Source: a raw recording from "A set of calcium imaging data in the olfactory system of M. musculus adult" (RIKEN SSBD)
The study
In vivo two-photon GCaMP imaging of the adult mouse olfactory system, from sensory neurons to mitral/tufted cells, comparing activity during nasal airflow and during odors at several dilutions.

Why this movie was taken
It is one of many recordings, not chosen for what it shows. A living, tracheotomized mouse receives artificial sniffs (one per 0.6 s, inferred) and "Hex" (hexanoic acid or hexanal, 1:100, inferred) for 12 s. Onset, about 55 s, is inferred from sampled trials of the series; no stimulus trace exists. GCaMP3 reports calcium in mitral/tufted cells, probably dendrites in glomeruli. Both panels show the same 306 x 24 µm strip (0.66 µm per pixel). Top: gray fluorescence, lightly smoothed. Bottom: dF/F against the 48-53 s mean, blurred by 4 µm: black no change, red, yellow and white increases, blue and cyan decreases. Each of 288 frames averages 3 scans, 0.097 s apart, covering 48.0-75.9 s of 81 s. There is no motion or bleaching correction, so movement or focus drift can mimic signal changes; the detector offset is not subtracted.

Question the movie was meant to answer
Does mitral/tufted fluorescence change with sniff cycles or around odor exposure, and if so where and when?

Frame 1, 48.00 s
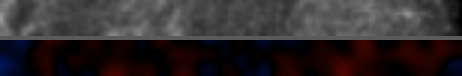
Mitral and tufted cells, the output neurons of the olfactory bulb, are resting between odors here, probably with some ongoing activity. Each typically sends a primary dendrite into one glomerulus, where its tuft receives glutamate from sensory axons that share one odorant receptor. Calcium enters the tuft through glutamate receptors and voltage-gated channels, and GCaMP3 brightens as it binds that calcium. Periglomerular and other local interneurons can inhibit the tuft, so fluorescence may fall as well as rise. Because airflow alone can drive many sensory neurons, partly through mechanosensation (PMC7378796), the artificial sniffs may move these cells rhythmically. The recording asks how that airflow drive compares with the response to Hex, expected near 55 s.

The indicator fills two broad, finely textured territories, about 90 µm (nearer the dark end) and 125 µm across, separated by a dimmer zone of about 50 µm. Glomeruli suit the first well and the second as a large one (median effective diameter about 78 µm, PMC12686850), although the strip is too narrow to show whole outlines. At the end opposite the dark one, a dark gap sets off about 10 µm of bright tissue, perhaps the edge of another glomerulus.

Relative to the 48-53 s mean, calcium signals show only weak, patchy rises and falls. The decrease in that edge tissue could be part of a sniff cycle, inhibition, noise or slight movement; one frame cannot tell.

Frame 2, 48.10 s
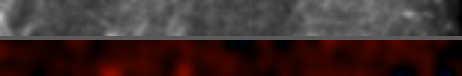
The mitral and tufted cells show no clear glomerular response over this tenth of a second. The GCaMP3 signal is about 7-9% above its mean along nearly the whole strip, in both presumed glomeruli and in much of the dimmer zone between them. A sniff could raise calcium in many tufts at once, since airflow can drive sensory axons feeding different glomeruli. However, such input would be expected to favour some glomeruli over others, and this weak rise does not follow their outlines.

A small tissue movement, especially in depth, also remains possible. The two strongest patches lie by bright processes at the strip's edge, where slight movement would change the signal. The edge tissue beyond the dark gap swings from about 7% below its mean to 8% above it. That speed does not exclude calcium, because GCaMP3 brightens within tens of milliseconds (half-rise about 35 ms at saturating calcium, PMC4630588), and the end of an inhibitory pause would appear as such a rise. Only a rise recurring about every 0.6 s would point to sniff-locked activity.

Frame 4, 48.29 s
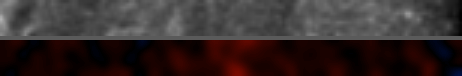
The mitral and tufted cells still show no glomerulus-wide response, and the weak, widespread rise is subsiding over these two tenths of a second. GCaMP3 signal falls back toward its mean through much of both presumed glomeruli. The stronger patches by the bright edge processes vanished within about 0.1 s. GCaMP3 typically needs several hundred milliseconds to release calcium and dim, so noise or slight movement explains those patches better than tuft activity.

The remaining rise is centred in the dimmer zone between the glomeruli, where a patch roughly 30 µm across is weakly raised. Dendrites or juxtaglomerular tufted cells there could be taking up calcium, since the signal built up over successive scans. However, the low baseline makes small fluctuations look larger in dF/F, as it probably also does for the decreases near the dark end. With less than one inferred sniff cycle seen so far, sniff-locking cannot yet be judged.

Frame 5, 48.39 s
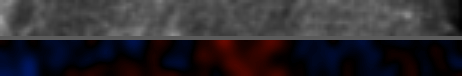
The dendrites in the dimmer zone between the two presumed glomeruli may be holding raised calcium while activity elsewhere falls. GCaMP3 signal there stays about 12% above its mean and now covers about 50 µm, rather than the 30 µm patch seen before, while both flanking glomeruli drop to just below their mean within a tenth of a second. Persistence over successive scans suits the indicator's slow decay, so weak spontaneous or airflow-driven input to tufts or juxtaglomerular cells in this zone is possible.

The flanking fall is only about 5% of fluorescence, small enough for calcium clearance in a tenth of a second, since GCaMP3 loses signal at 1-5 per second (PMC4630588). A pause in input, inhibition, or a slight focus shift could each explain it. The edge tissue beyond the dark gap is falling too, from about 10% above its mean 0.2 s ago to 4% below. This rise and fall over about 0.4 s would fit one sniff cycle, but less than one inferred cycle has passed, so sniff-locking remains untested.

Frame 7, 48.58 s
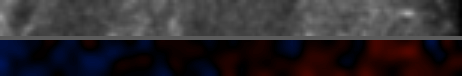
The edge tissue beyond the dark gap has now completed about one inferred sniff cycle, and the two presumed glomeruli diverge slightly. GCaMP3 signal in the edge tissue was low at 48.00 s, rose to about 10% above its mean, reached 14% below at 48.49 s and is recovering, as repeated airflow drive would produce. In the glomerulus nearer the dark end, signal stays just below its mean for 0.1 s, then rises to about 6% above it, while the other glomerulus remains slightly below. This suits airflow reaching different receptors' sensory axons with different strength or timing, their glutamate then driving the tufts in each glomerulus. A fast rise is compatible with calcium entry, but the small bright structure there also sharpens, so a focus shift could contribute.

The raised signal in the dimmer zone fell from 12% to about 3-4%, so any held calcium there was brief. The widespread rise at 48.10 s came about 0.5 s earlier, in a different pattern. One cycle cannot establish sniff-locking; a true airflow drive should return every 0.6 s.

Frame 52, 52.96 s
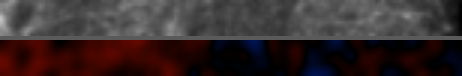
The mitral and tufted cells follow the sniffs weakly but regularly before any odor. Over these 4.4 s, GCaMP3 signal beyond the dark gap rises and falls every 0.6 s, by about 13% either side of its running mean, through seven successive cycles. The same rhythm runs at about 5% in both presumed glomeruli and 4% in the zone between, well above fluctuations at other rates. Airflow probably opens mechanosensitive pathways in sensory neurons at each sniff, and their glutamate drives the tufts. The edge tissue, perhaps another glomerulus, would then receive the strongest airflow input.

The nearer glomerulus peaks slightly ahead of the other. Single cycles still vary: the rise at 52.96 s is clear through the farther glomerulus and the edge tissue, while the nearer one stays near its mean.

Sideways movement locked to this rhythm is below about 0.3 µm, too little to make it, and the barely labelled dark end hardly takes part. Movement in depth paced by the sniff pump remains possible. Mean calcium does not build up; it sinks by about 7-10% in the nearer glomerulus and the zone.

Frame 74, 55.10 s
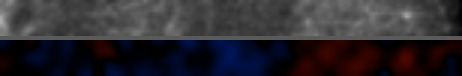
The mitral and tufted cells still show no odor response at the estimated onset, and the airflow rhythm continues. Beyond the dark gap, GCaMP3 signal keeps its swing of about 13% either side of the running mean, with lows at 53.35, 53.93 and 54.51 s. The farther glomerulus follows at about 6%, rising in each of these cycles; its latest wave climbs from 8% below its mean to 9% above between 54.51 and 54.80 s, then subsides by 55.00 s. Repeated airflow-driven glutamate release onto its tufts explains this better than isolated spontaneous events. The nearer glomerulus swings less reliably over these two seconds.

The nearer glomerulus then brightens from about 8% below to 7% above its mean within 0.1 s, while the zone between stays below its mean. This could be the next airflow wave or the start of Hex excitation; delivery and sensory transduction add delay, and a single scan group is too brief to tell. Movement in depth with each sniff is not excluded, but the different sizes of the swings along the strip suit unequal sensory drive. A true odor response should exceed these waves and persist.

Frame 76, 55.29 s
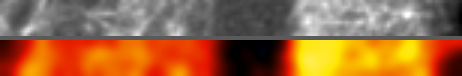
The mitral and tufted cells of both presumed glomeruli now respond strongly, most likely to the first sniff carrying Hex. GCaMP3 signal jumps across the glomerulus nearer the dark end within about 0.1 s and climbs further in the next 0.1 s. The other glomerulus starts weakly, then catches up partway. Odor-driven sensory axons are probably releasing glutamate onto the tufts, opening receptors and voltage-gated channels that admit calcium. Stronger receptor activation by Hex could explain the nearer glomerulus's larger, apparently earlier rise.

The zone between them, about 50 µm wide, stays near its mean, with sharp borders on both sides. Together with fine tuft-like processes brightening in place, this argues against a focus shift as the main cause. The weak rise at 55.10 s, which I called too brief to judge, now looks like the likely start of this response. Without a stimulus trace, Hex remains the inferred cause, and persistence is still untested.

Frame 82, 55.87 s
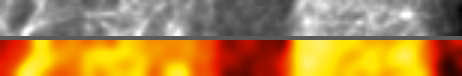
The mitral and tufted cells hold their presumed Hex response into what is probably a second odor-laden sniff. GCaMP3 signal peaks in both glomeruli around 55.39-55.49 s, sags until 55.68 s without nearing baseline, then recovers by 55.87 s. The farther glomerulus now comes close to the nearer one. Renewed glutamate release onto tufts still loaded with calcium could produce this partial fall and rebound, and its timing suits the inferred 0.6 s sniff.

The zone between them rises as the glomeruli dip, peaks at about 48% with the trough at 55.68 s, then eases. Delayed activity in dendrites there is the likelier reading, because fine structure within the zone becomes clearer as it brightens. The nearer glomerulus keeps its fine tuft texture through the trough and the farther one loses little, so a focus shift is not needed for this rhythm, although a small one cannot be excluded.

Beyond the dark gap the edge tissue behaves differently. It climbs smoothly to about 45% above its mean and no longer dips with each sniff, as if Hex had replaced its airflow rhythm with steady excitation. Some of that rise may be light from the active glomerulus beside it.

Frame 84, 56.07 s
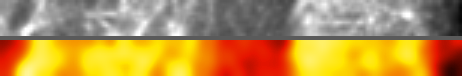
The mitral and tufted cells strengthen their presumed Hex response through this second sniff, and both glomeruli now reach similar elevation, about 135-140% above their pre-odor mean. GCaMP3 signal in the farther glomerulus climbs mostly within the first 0.1 s, then levels off, while the nearer one barely gains and dims slightly by the second scan group. Renewed glutamate release onto tufts that had not cleared their calcium would let the weaker glomerulus catch up; the nearer one has just passed the peak of its cycle, no higher than in the first sniff, so its drive or the indicator may be near a limit.

The zone between them keeps rising through both scans, from about 36% to 58%, as faint thin processes become clearer within it. It again lags the glomeruli, but this time rises while they stay high and their fine tufts remain sharp. That makes a focus shift an insufficient explanation and delayed calcium entry into dendrites there more plausible. Out-of-focus fluorescence from active neuropil could still contribute.

The edge tissue beyond the dark gap stays level at about 42-45%, still without a sniff wave.

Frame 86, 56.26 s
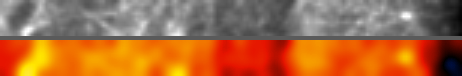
The mitral and tufted cells of both glomeruli are shedding calcium between odor-laden sniffs, probably because glutamate release has paused and local inhibition may be curbing their tufts. GCaMP3 signal drops in the nearer glomerulus within 0.1 s, while the farther one falls little at first and more in the next 0.1 s. The nearer one also rose first at 55.29 s, so it may run earlier in each cycle. Both stay well above their pre-odor mean, and this decline comes about 0.6 s after the 55.68 s trough, supporting a sniff rhythm riding on a sustained response.

The zone between them edges up, then falls with the glomeruli. It thus lags slightly rather than opposing them, unlike at 55.68 s.

The nearer glomerulus falls from about 134% to 82% in 0.2 s, about as fast as GCaMP3 can dim (1-5 per second, PMC4630588), and its fine tuft texture is not lost, so calcium clearance suffices without a focus shift. Beyond the dark gap, the edge tissue remains high at about 46% and shows no dip at this trough. Its steady excitation there, without the rhythm of its neighbour, suggests that scattered neighbouring light is not the whole signal.

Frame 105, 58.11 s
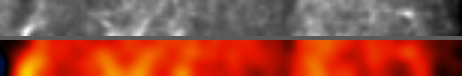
The mitral and tufted cells of both glomeruli keep responding about 3 s after presumed Hex onset, now as a clear sniff-by-sniff calcium rhythm on a sustained rise. The farther glomerulus was strongest at 57.24 s, about 150% above its mean, by when the nearer one's peaks had already fallen from 144% to about 94%. Over the latest cycle, GCaMP3 signal climbs from a trough at 57.53 s to a peak near 57.82 s and reaches another trough by 58.11 s, about 0.6 s later, without returning to its pre-odor mean. The nearer glomerulus rises and falls slightly earlier within that cycle, by less than one scan group, supporting a real timing difference, perhaps from earlier or stronger sensory input.

In the farther glomerulus, oblique dendrite-like processes carry the strongest signal and stay visible at this trough, so its weakening is probably mostly calcium clearance and paused glutamate release. The zone between still lags.

Beyond the dark gap, the edge tissue loses its early excitation, sinking from about 46% at 56.26 s through 25% at 57.53 s to near its mean now. It does so almost without a sniff wave. Local inhibition or weakened sensory drive could both end its excitation and suppress the airflow rhythm it had before Hex; slow drift alone would not remove that rhythm.

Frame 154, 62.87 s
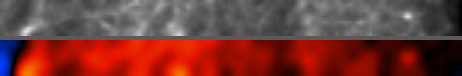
The mitral and tufted cells still follow each presumed Hex sniff about 7.6 s after onset, but their sustained calcium is lower, most clearly in the nearer glomerulus. GCaMP3 signal there falls to about 25% above its pre-odor mean at the troughs, against 55% at 58.11 s, and its peak near 62.58 s only matches that earlier trough. The farther glomerulus sinks to about 49% yet peaks at about 81% near 62.68 s, so it remains the stronger, as it has been since about 56.3 s. Sensory adaptation, depleted glutamate release or feedback inhibition, acting unequally, could cause this and let calcium clear further between sniffs. After prolonged odor, loss of glomerular response has been traced to the sensory neurons (PMC4585128).

The nearer glomerulus still leads, by about 0.07 s averaged over cycles. The zone between starts rising as the nearer one peaks and stays high while that one falls, strengthening the case for delayed dendritic calcium there.

Beyond the dark gap, the edge tissue has sunk steadily from near its mean to about 25% below, and its sniff rhythm remains about a quarter of the pre-odor size. The same decline follows Hex in three other trials of this field, which favours odor-linked inhibition or lost sensory drive over drift.

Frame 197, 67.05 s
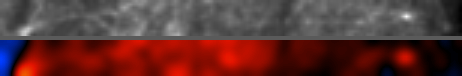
The mitral and tufted cells still follow every sniff about 12 s after onset, near the expected end of Hex, and their peaks have outlasted their sustained calcium. From the trough near 66.5 s, GCaMP3 signal rises first in the nearer glomerulus, then in the farther one, and both stand high at 66.76 s. By 67.05 s much of the nearer glomerulus is close to its pre-odor mean, whereas the farther one stays weakly raised. Each sniff therefore still drives strong glutamate release, probably with less carried over between sniffs.

The zone between is lowest as the glomeruli climb, rises abruptly at 66.86 s and remains raised after both have fallen. Averaged over Hex cycles it lags the nearer glomerulus by about 0.15 s and the farther by 0.08 s. This repeated lag, within a bounded area, suggests that it may be a dim third glomerulus with later input or delayed by inhibition.

The small bright structure near the dark end, about 6 µm across, stays 49-87% above its mean, more than the tissue around it. It is similarly raised late in Hex in three other trials, so a small cell or thick dendrite there probably holds calcium of its own.

Beyond the dark gap, the edge tissue stays 17-30% below its mean with only a weak sniff wave, as if still suppressed.

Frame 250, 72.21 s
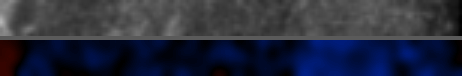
The mitral and tufted cells of both presumed glomeruli have lost their Hex response about 5 s after its expected end, while the airflow rhythm has returned. The last strong wave came at 66.76 s. The nearer glomerulus then dropped below its mean by 67.6 s and to about 17% below by 68.2 s, where it stays. A thin process running about 70 µm through the farther glomerulus stayed about 50% above its mean until 68.1 s, after the tuft around it had cleared, and faded by about 69.5 s. The small bright structure near the dark end also outlasted its surroundings, then sank well below its mean.

Beyond the dark gap, the edge tissue was released from its long decrease around 67.8-68.0 s and again swings about 12% either side of its running mean every 0.6 s. Sniffing evidently continued, and Hex had suppressed both this tissue's calcium and its airflow rhythm. Inhibition from odor-driven circuits, or Hex acting on its sensory neurons, could do that.

The farther glomerulus and the zone follow the airflow at about 2%, and the nearer one at about 1%, weaker than before Hex. Lingering inhibition or adapted sensory axons could explain the nearer one's deep, quiet state, which recurs after Hex in three other trials; bleaching or drift would not favour it so consistently.

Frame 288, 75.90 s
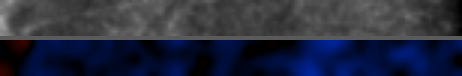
The mitral and tufted cells stay free of large calcium waves about 9 s after the expected end of Hex, but they still follow the airflow. Beyond the dark gap, GCaMP3 signal swings about 11% either side of its running mean at each 0.6 s sniff, essentially its pre-odor rhythm. The farther glomerulus and the zone between follow at about 3-4%. The nearer one follows at about 2%, twice its size in the preceding seconds but still half its pre-odor size. Its mean also begins to climb, from about 17% to 13% below the pre-odor level. Its tufts are probably recovering from adaptation or lingering inhibition.

The dip at 75.41-75.51 s, eased by 75.71 s, is one of these waves. It is deepest in the edge tissue, clear in the farther glomerulus and slight in the nearer one. The small bright structure near the dark end shows almost no sniff rhythm; its flicker here is close to noise.

Mean signal elsewhere stays 6-12% low, which could include bleaching or drift. Strong sniff-locked calcium in the two glomeruli thus appeared only around presumed Hex, while weak airflow-locked signals ran before and after it. Movement in depth could add to them, but the edge tissue's loss of rhythm during Hex argues that they are mainly neuronal.

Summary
Olfactory sensory axons carrying the same receptor release glutamate in a glomerulus. This excites mitral and tufted dendrites, and GCaMP3 reports the calcium that enters. From 48 to 55 s, sniffed air alone probably drove a weak 0.6 s rhythm, about 5% either side of the running mean in two presumed glomeruli and 13% in tissue beyond a dark gap, perhaps the edge of another. At 55.1-55.3 s the two glomeruli brightened within a few scan groups, fitting the expected arrival of Hex. Their calcium was highest over roughly the first 2 s, then settled lower while rising and falling every sniff. Each sniff probably renewed glutamate release before the tufts, and the slow indicator, had recovered. The glomerulus nearer the dark end led by about 0.07 s; the zone between followed it by 0.15 s, perhaps as a dim third glomerulus. The edge tissue did the opposite: a smooth early rise of up to 49%, then a decline to 20-30% below its mean with its rhythm nearly lost. After the last strong wave at 66.76 s the glomeruli cleared by about 67.6-68.3 s, while the edge tissue's rhythm returned around 68 s. The nearer glomerulus stayed 13-19% below baseline and recovered its weak airflow rhythm only partly by 75.9 s.

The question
Yes. Fluorescence changes with sniff cycles both outside and during odor. Before Hex, the 0.6 s rhythm exceeds fluctuations at other rates in the edge tissue (13%), both glomeruli (5%) and the zone (4%); after Hex it persists at about 11-12% in the edge tissue and 1-4% elsewhere. During Hex it grows to about 20% in the glomeruli and 11% in the zone, on mean rises in the glomeruli of about 105-115% early and 35-50% late, and shrinks to about 4% in the edge tissue. Three other Hex trials of the same field repeat these patterns. Sideways movement locked to the rhythm is below about 0.3 µm, and loss of the edge rhythm during Hex is hard to explain by movement alone, though movement in depth may contribute. Without stimulus or sniff traces, or a clean-air trial, the cause and the absolute sniff phase remain inferred.

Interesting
1. Hex first raises, then suppresses the edge tissue and its airflow rhythm, which returns within about a second of the last odor wave. One glomerulus may thus lose its airflow signal while its neighbours are excited. Sure of the pattern, which recurs in all four trials; unsure whether inhibition or Hex acting on its sensory neurons causes it. Test by imaging its sensory axons and blocking GABA receptors locally.

2. The nearer glomerulus leads the farther by 0.06-0.07 s and the zone lags it by 0.14-0.16 s in all four trials, with the same order before Hex. Receptor sensitivity or inhibition could set each glomerulus's sniff phase. Sure of the order, less of the cause. Test with faster imaging, sniff traces and odor dilutions.

3. Sustained calcium fell to about 35-43% of its early level during Hex while the size of each sniff wave kept 70-80%, and afterwards the nearer glomerulus went below baseline with a weakened airflow rhythm. The decline and the undershoot recur in all four trials. Adaptation, presynaptic depression or feedback inhibition may be shared causes. Compare sensory-axon and mitral/tufted imaging.

4. After the last wave, a thin process about 70 µm long in the farther glomerulus held calcium up to 2 s longer than the tuft around it. Similar after-signals appear in the other trials. Dendrites sharing a glomerulus may differ in after-activity or clearance. Moderate confidence; test with sparsely labelled tufts.

